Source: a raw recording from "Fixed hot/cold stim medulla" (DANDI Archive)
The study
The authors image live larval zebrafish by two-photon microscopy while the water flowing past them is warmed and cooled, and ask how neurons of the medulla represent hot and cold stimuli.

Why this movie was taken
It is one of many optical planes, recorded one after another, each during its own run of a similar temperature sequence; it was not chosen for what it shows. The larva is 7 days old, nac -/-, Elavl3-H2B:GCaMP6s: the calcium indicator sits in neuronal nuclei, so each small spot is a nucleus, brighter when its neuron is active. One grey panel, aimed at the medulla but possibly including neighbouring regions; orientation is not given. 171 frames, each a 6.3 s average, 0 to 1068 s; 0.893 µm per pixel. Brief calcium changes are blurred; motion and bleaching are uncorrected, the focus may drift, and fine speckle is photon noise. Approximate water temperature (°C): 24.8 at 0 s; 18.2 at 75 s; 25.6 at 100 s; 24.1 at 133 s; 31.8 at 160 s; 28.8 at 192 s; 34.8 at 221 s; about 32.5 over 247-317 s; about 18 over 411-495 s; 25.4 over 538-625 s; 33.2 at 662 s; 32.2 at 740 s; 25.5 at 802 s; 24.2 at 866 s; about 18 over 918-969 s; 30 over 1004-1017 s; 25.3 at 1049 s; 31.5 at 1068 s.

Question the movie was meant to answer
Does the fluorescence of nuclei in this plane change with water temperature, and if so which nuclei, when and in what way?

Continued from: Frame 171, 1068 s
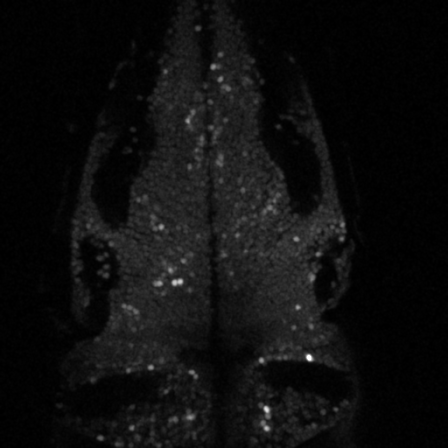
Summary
Neurons of the larval medulla represent temperature through small, partly distinct groups, probably driven by relayed trigeminal and spinal sensory input. Cooling recruited the most cells: about a fifth of the imaged tissue at each arrival near 18 °C, against less than a tenth in heat outside brief bursts. Each drop to about 18 °C (24-75, 317-411 and 866-918 s) drove lateral neurons beside the broad-end pockets on both sides, more strongly on one, before scattered medial cells filled in. Cooling from 32 to 25 °C (740-802 s) evoked a smaller version, which faded once the temperature nearly stopped falling. In both long cold holds many cells faded, while a compact core fired on until rewarming (about 503-515 and 974-980 s). Heat recruited fewer cells: a compact cluster on the weaker side in each heating, and neurons along the inner neuropil edges. The stronger-side cold group was near baseline in the hot holds. Two sudden bursts crossed both sides, at 754 s, probably with a swim attempt, and at 993-999 s, probably triggered by fast warming out of the cold. At 1068 s activity was sparse again.

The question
The movie answers this well for cold and partly for heat. The lateral groups and many medial nuclei brighten with every cooling to 18 °C; the core holds in the cold and collapses on rewarming while the anatomy is nearly steady. Cooling-sensitive, adapting and tonic components are all present. Lateral activity begins at 27 to 28 °C when the water cools from 32 °C, but within seconds when it cools from 24 °C, so both falling temperature and the temperature reached matter; no fixed threshold is established. Heat responses are best supported by the compact cluster: in closely similar planes it is bright in both hot holds and dark at 25 °C. The other heat effects are uncertain, because the plane moves systematically with temperature, most of all during warming, and tapering-end flares recur mainly when one particular depth comes into focus. No dedicated sustained warming response is established. Other depths in this fish also respond mainly to cold, but one plane of another larva was dominated by heat, so the balance may depend on the fish or depth. Registration in depth, behaviour and regression are needed to assign single nuclei.

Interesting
1. The compact heat-active cluster outlasts long heat. It stayed bright until 377 s and about 804 s, well into cooling, but faded sooner after the shorter heating at 160 s and the warm step at 1005-1024 s. This could be a short memory that builds with heat duration, perhaps from local excitation. Confidence is moderate to low, because the plane changes during each fade. Heat pulses of varied duration with focus held by depth correction, and ablation of the cluster, would test it.

2. The cold response divides in space: pocket-side cells adapt while a medial core persists, seen in two holds (433-465 and 942-967 s). Change and absolute cold may be carried by separate cell types. I am fairly confident of the split, less of the cell types. Cold steps and ramps with transmitter markers would test it.

3. The burst at 993-999 s fills lengthwise columns but spares the medial broad-end region, and a burst occurs at the same moment in three other planes of this fish. Fast warming out of the cold may therefore reliably provoke a motor or arousal state, whereas the burst at 754 s did not recur consistently. I am fairly confident of the timing, less of the cause, since movement accompanies it. Repeated fast warming from several starting temperatures, with tail tracking or fictive-swim recordings in paralysed fish, would decide.

